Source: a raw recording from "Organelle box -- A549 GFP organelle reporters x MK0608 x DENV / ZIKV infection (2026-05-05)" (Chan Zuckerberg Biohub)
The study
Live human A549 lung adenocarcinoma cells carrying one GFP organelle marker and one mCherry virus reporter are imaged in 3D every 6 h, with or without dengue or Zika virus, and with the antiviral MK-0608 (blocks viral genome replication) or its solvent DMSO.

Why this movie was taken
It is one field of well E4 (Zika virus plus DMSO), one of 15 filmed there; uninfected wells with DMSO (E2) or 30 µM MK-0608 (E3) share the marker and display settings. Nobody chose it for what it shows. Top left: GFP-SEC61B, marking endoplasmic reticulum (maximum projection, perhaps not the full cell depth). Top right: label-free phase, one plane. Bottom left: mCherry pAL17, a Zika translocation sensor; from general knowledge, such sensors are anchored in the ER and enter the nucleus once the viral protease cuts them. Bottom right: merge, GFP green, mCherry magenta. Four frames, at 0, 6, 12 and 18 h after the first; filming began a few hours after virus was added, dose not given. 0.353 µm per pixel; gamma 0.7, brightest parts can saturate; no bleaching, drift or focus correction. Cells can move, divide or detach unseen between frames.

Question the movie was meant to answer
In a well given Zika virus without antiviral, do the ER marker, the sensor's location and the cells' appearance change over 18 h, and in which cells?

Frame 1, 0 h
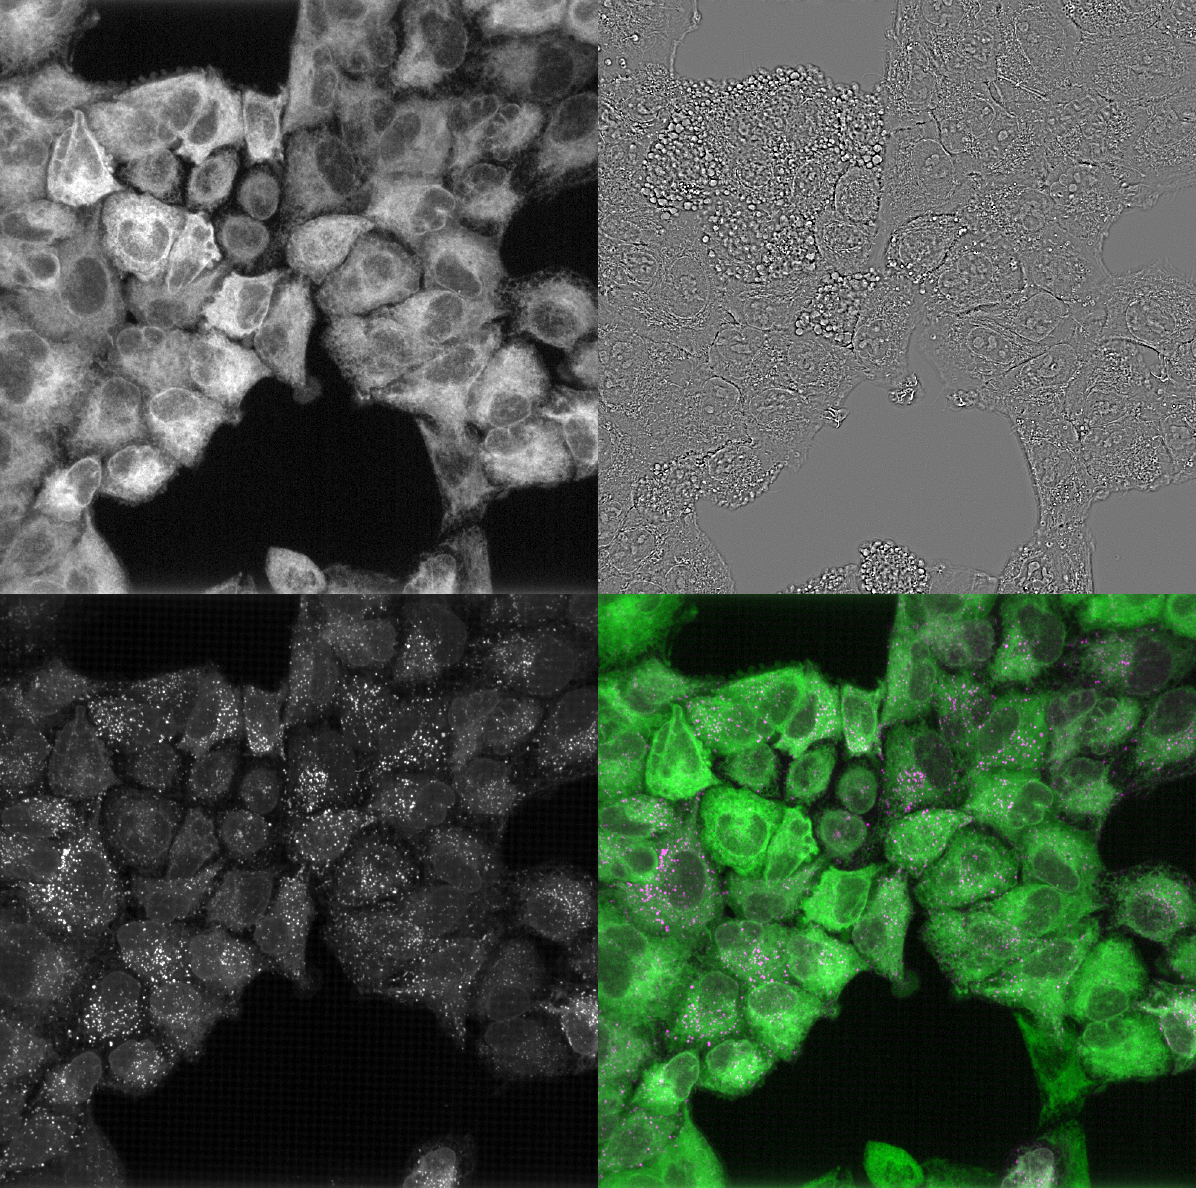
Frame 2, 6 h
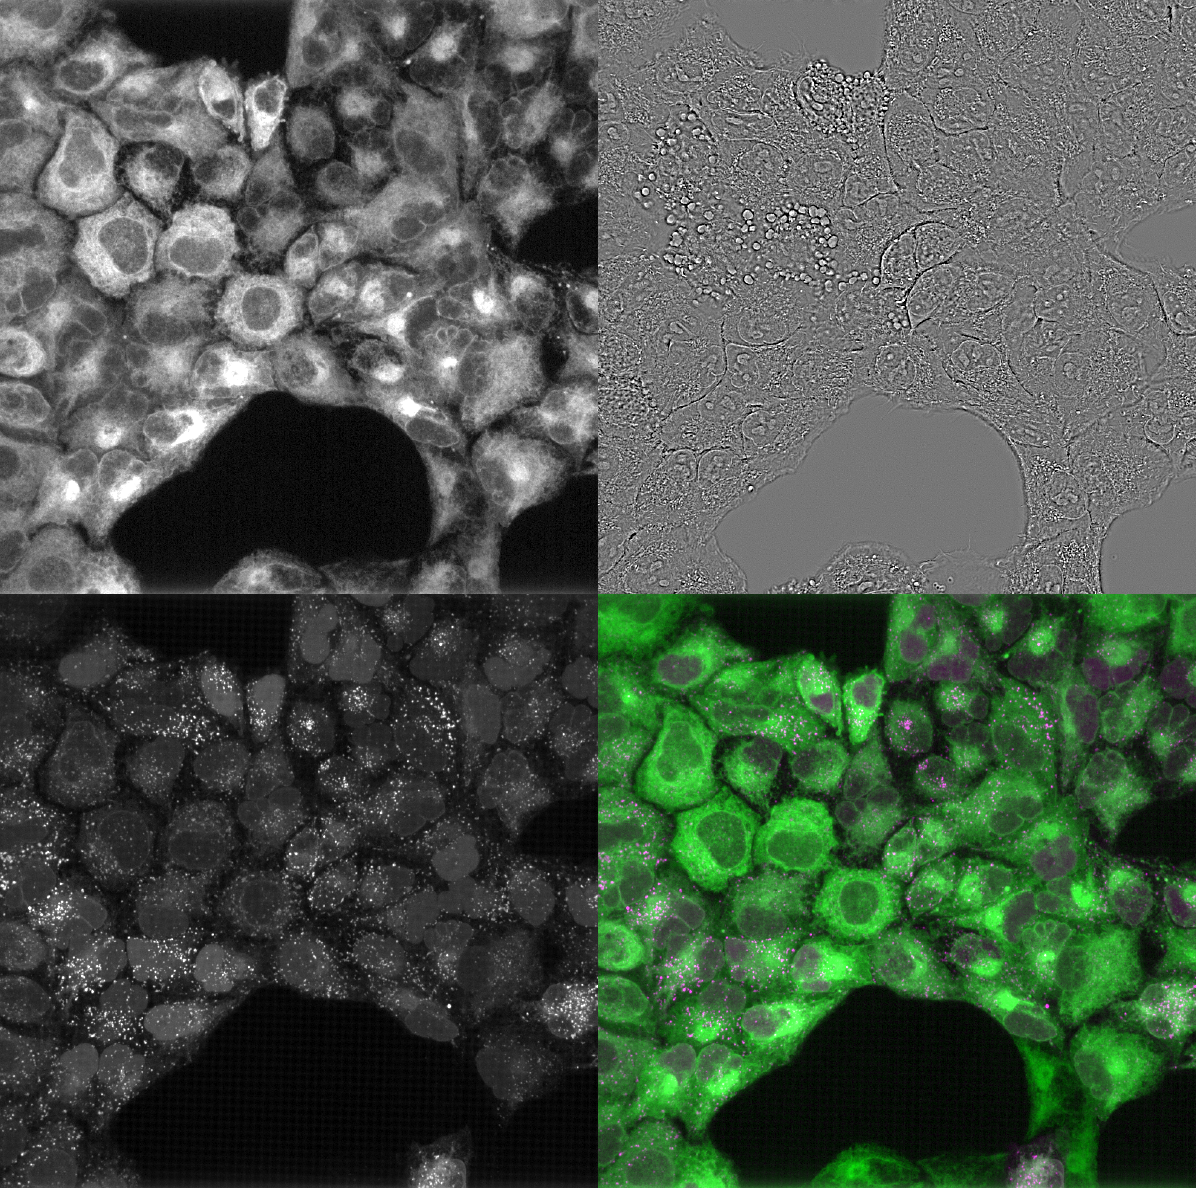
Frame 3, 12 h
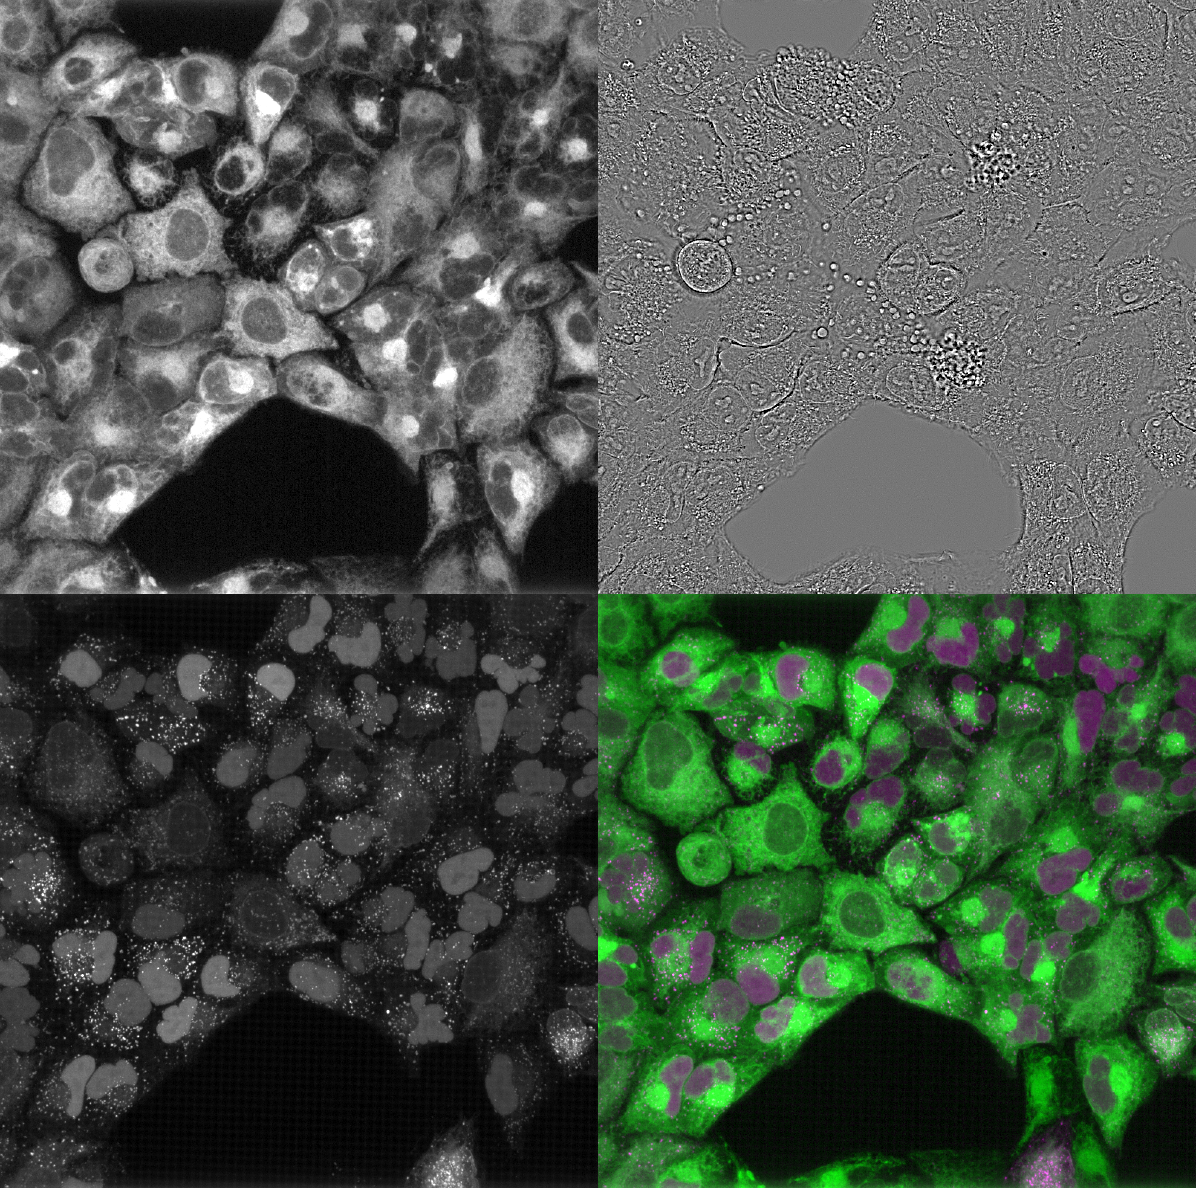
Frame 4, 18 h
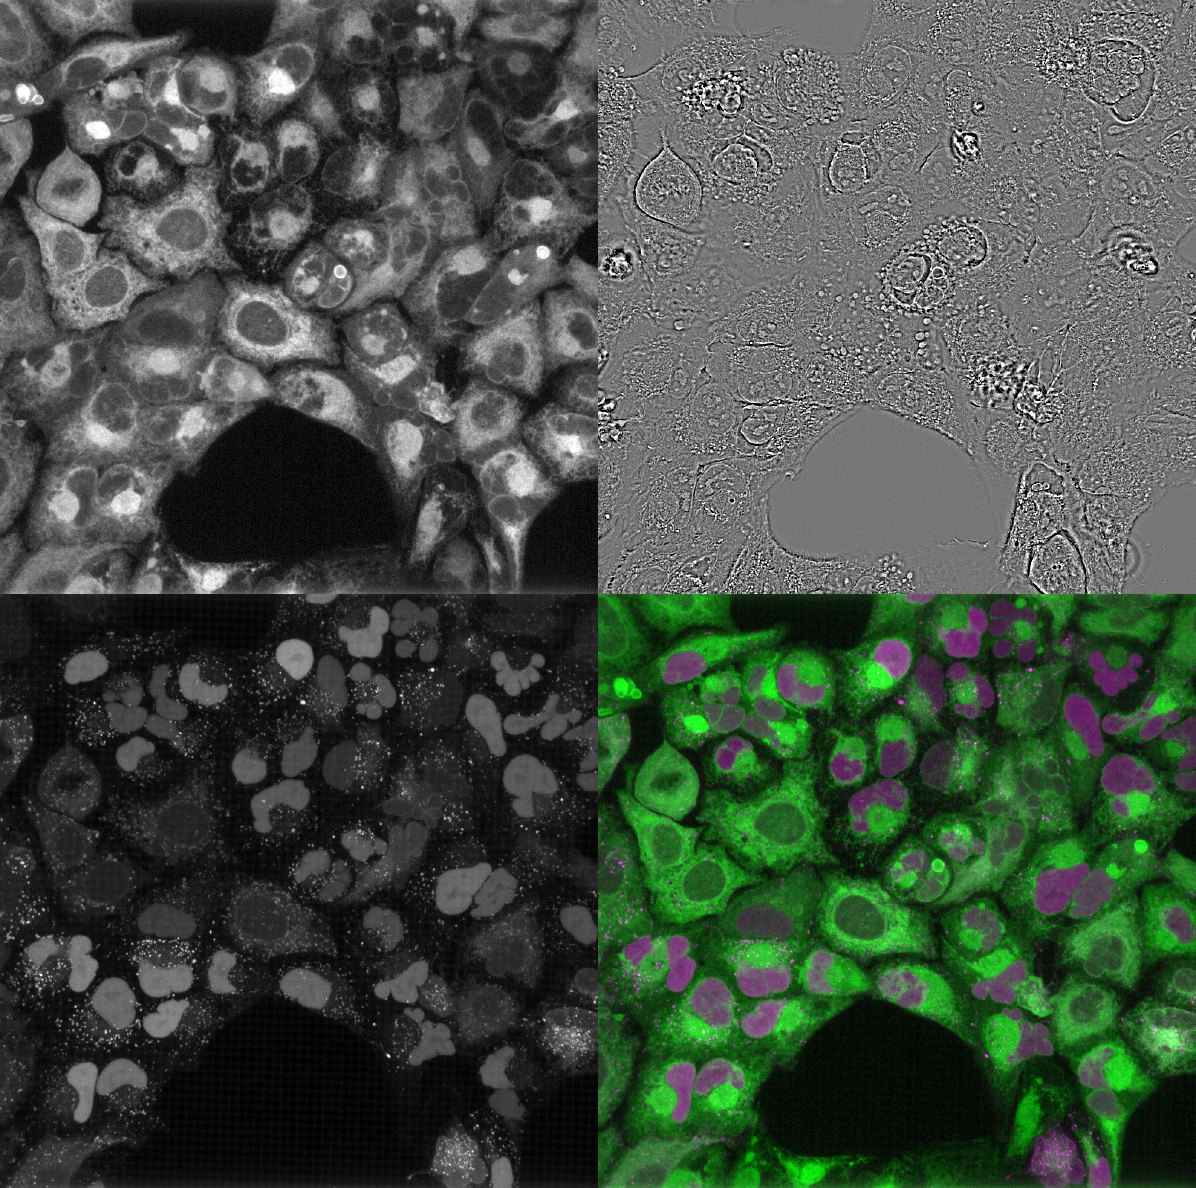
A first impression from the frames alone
The non-responding cells may already be recognisable at 0 h: strong SEC61B, few sensor puncta, and origin in or near the globule-bearing patch. Frames: most cells that keep a mesh ER and smooth dim nuclei at 12-18 h lie together left of centre. That area at 0 h held bright-SEC61B cells, many under refractile globules and with few mCherry puncta. Inference: outcome may depend on a pre-existing state rather than chance. Cells that were blebbing, rounded or recently respread may have bound less virus, high SEC61B may alter translocon or ER behaviour, or these may be a related clone with low permissiveness. Counter-evidence in the same field: bright cells along the upper gap respond strongly, so SEC61B level alone cannot decide the outcome. This goes further than the notes, which treated the globules as unrelated to the response.

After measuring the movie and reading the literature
Some cells without Zika signs looked different earlier
In four fields of one well given Zika virus, 14 of 25 cells with a bright ER marker and few sensor specks at the first frame showed no clear infection signs 18 hours later, against 14 of 94 other cells, but the link was absent in one field, was judged by eye, and may partly reflect weak sensor, cell shape and related neighbours.

What is missing comes first: no blinded tracking, second infected well, pre-virus frame or viral stain, so cause and timing are untested.

In this well given Zika virus without antiviral, most cells answer alike: SEC61B condenses beside the nucleus and the sensor fills the nucleus. ER concentration by Zika is published. Could the minority that do not answer be recognised at the first frame?

For four adjacent cells left of centre, the description holds. They keep a mesh ER and a dim nucleus through all four frames; one yields two cells and another rounds up, while neighbours respond. At 0 h they were bright in SEC61B (5 of 28 responders exceed the dimmest of them) and lay under globules. Their puncta were only moderately few: 12 of 28 responders had fewer than one of them.

As a wider rule it is weak. I followed 119 cells by hand, unblinded, in four fields. Of 25 bright and puncta-poor cells, 14 did not respond, against 14 of 94 others. So 11 of 25 were mispredicted, half of the non-responders looked different, and field E4_12 shows nothing (0/2 vs 6/24). When probable sisters are merged and the main field is left out, SEC61B and puncta lose significance (p=0.12 and 0.16); low sensor level and a post-hoc ratio remain. Untracked maps support SEC61B in one of four fields and puncta in two.

Low sensor level is an awkward predictor, since such a cell gives a dim nucleus whatever happens. This does not explain the four main cells, whose sensor level is ordinary and ER unchanged. The projection can: thick, contracted cells look brighter, and these lose more than half their signal as they flatten. It cannot explain the different ER pattern later.

Globules do not decide the outcome. Covered cells at the upper gap, lower left and in E4_12 respond, and similar globules occur in both uninfected movies opened. They follow single-cell outlines, so surface blebs are likely (inference).

Whether the difference precedes infection is open. Two of four infected fields have lower median SEC61B at 0 h than both controls. Responders show no raised nuclear sensor ratio at 0 h, but that measure missed a visibly bright nucleus at 6 h.

Nearest known work: single-cell sequencing found SEC61B underexpressed in Zika-infected cells, read as a response, and surviving reporter-negative A549 cells are published. That cell features predict infection is established for other viruses. Left as possibly new is ER-marker level hours before the visible response: a modest lead from one well, worth blinded tracking of all 15 fields.

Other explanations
1. Reporter bias, about 35% as main cause outside the main field: low-sensor cells give dim nuclei and puncta and are called NR. For: sensor level is the most robust predictor. Against: A-D have ordinary sensor level (0.135, 0.100, 0.117, 0.082; R median 0.106) and mesh ER; other NR also look mesh-like by eye, not scored.
2. Chance and relatedness, about 30% for the A-D cluster: four touching cells may be about one event. For: SEC61B p=0.12 with sisters collapsed and main excluded; NR adjacent in E4_12 (p=0.043; 0.091 and 0.129 in E4_10, E4_2). Against: p=0.025 with main included. Lineage unseen.
3. Shape: brightness is contraction or thickness in a projection; contributes, about 60%. For: A-D dim by more than half while spreading; texture correlates with SEC61B in main (rho 0.55) and E4_12 (0.49). Against: A-D look brighter than many neighbours at 6-12 h.
4. Globules or blebbing prevent response: about 8%. Highest-texture cells: NR 3/7 main (vs 4/28 below), 0/5 E4_12, 1/5 E4_10, 1/2 E4_2. Covered cells respond.
5. Response already under way at 0 h (dimmed SEC61B or translocation): about 20%, not excluded. Two E4 fields have lower median SEC61B (0.233, 0.263) than both controls (0.285, 0.289), two do not (0.293, 0.309). The ratio in a check was not raised in responders, but it reads 0.30 for responder I at 6 h although its nucleus is visibly bright, so it misses early cases.
6. Late responders, not resistant cells: open.
7. SEC61B-GFP overexpression protective: about 5%, untested.

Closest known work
Nearest opened: PMC5826272 (passages): single-cell RNA-seq of dengue and Zika infection; extreme heterogeneity; SEC61B overexpressed in dengue but underexpressed in Zika infection. Same: SEC61B inverse to Zika load in single cells. Differs: mRNA, snapshots, read as infection response. Left as possibly new: SEC61B-GFP level hours before the visible response, in tracked live cells.
PMC5850402 (opened, passages): cleavable Zika nuclear reporter in live A549; reporter-negative cells in infected cultures mostly survive. Same virus, line and sensor principle; no prior-state prediction in the passages read.
PMC9640912 (opened, passages): dual ER and nuclear reporter in dengue-infected U2OS; ER signal rises with infection. ER as consequence.
PMC10754076 (opened, passages): Zika concentrates ER perinuclearly, the responders' look.
PMC10374626 (opened, passages): imaged cell features predict HSV-1 infection; cites Snijder 2009. Same kind of idea; different virus and a multiplexed staining method.
PMC7055913 (abstract only): metabolic state before virus predicts HIV-1 fusion.

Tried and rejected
- Untracked-map script gave NaN from a boolean filter; replaced by a check.
- Tile correlation of SEC61B with puncta is positive or near zero in every frame, uninfected included (loose threshold): bright areas are not generally puncta-poor.
- Globule cover as predictor: rejected as a rule, although main alone leans that way (3/7 vs 4/28).
- Sensor ratio at 0 h: no excess in responders (NR rank 0.616, p=0.016, higher in NR), but the test missed a visible case at 6 h, so it does not exclude early response. It detects late cases.
- Puncta normalised to sensor level: not significant after collapsing sisters (p=0.14).
- E4_12 puncta point the other way (AUC 0.55).
- Weak or moderate responders (525,460; 192,308 in main) were counted R; 425,205 has an uncertain track and was counted NR; a border cell (540,14) was included.

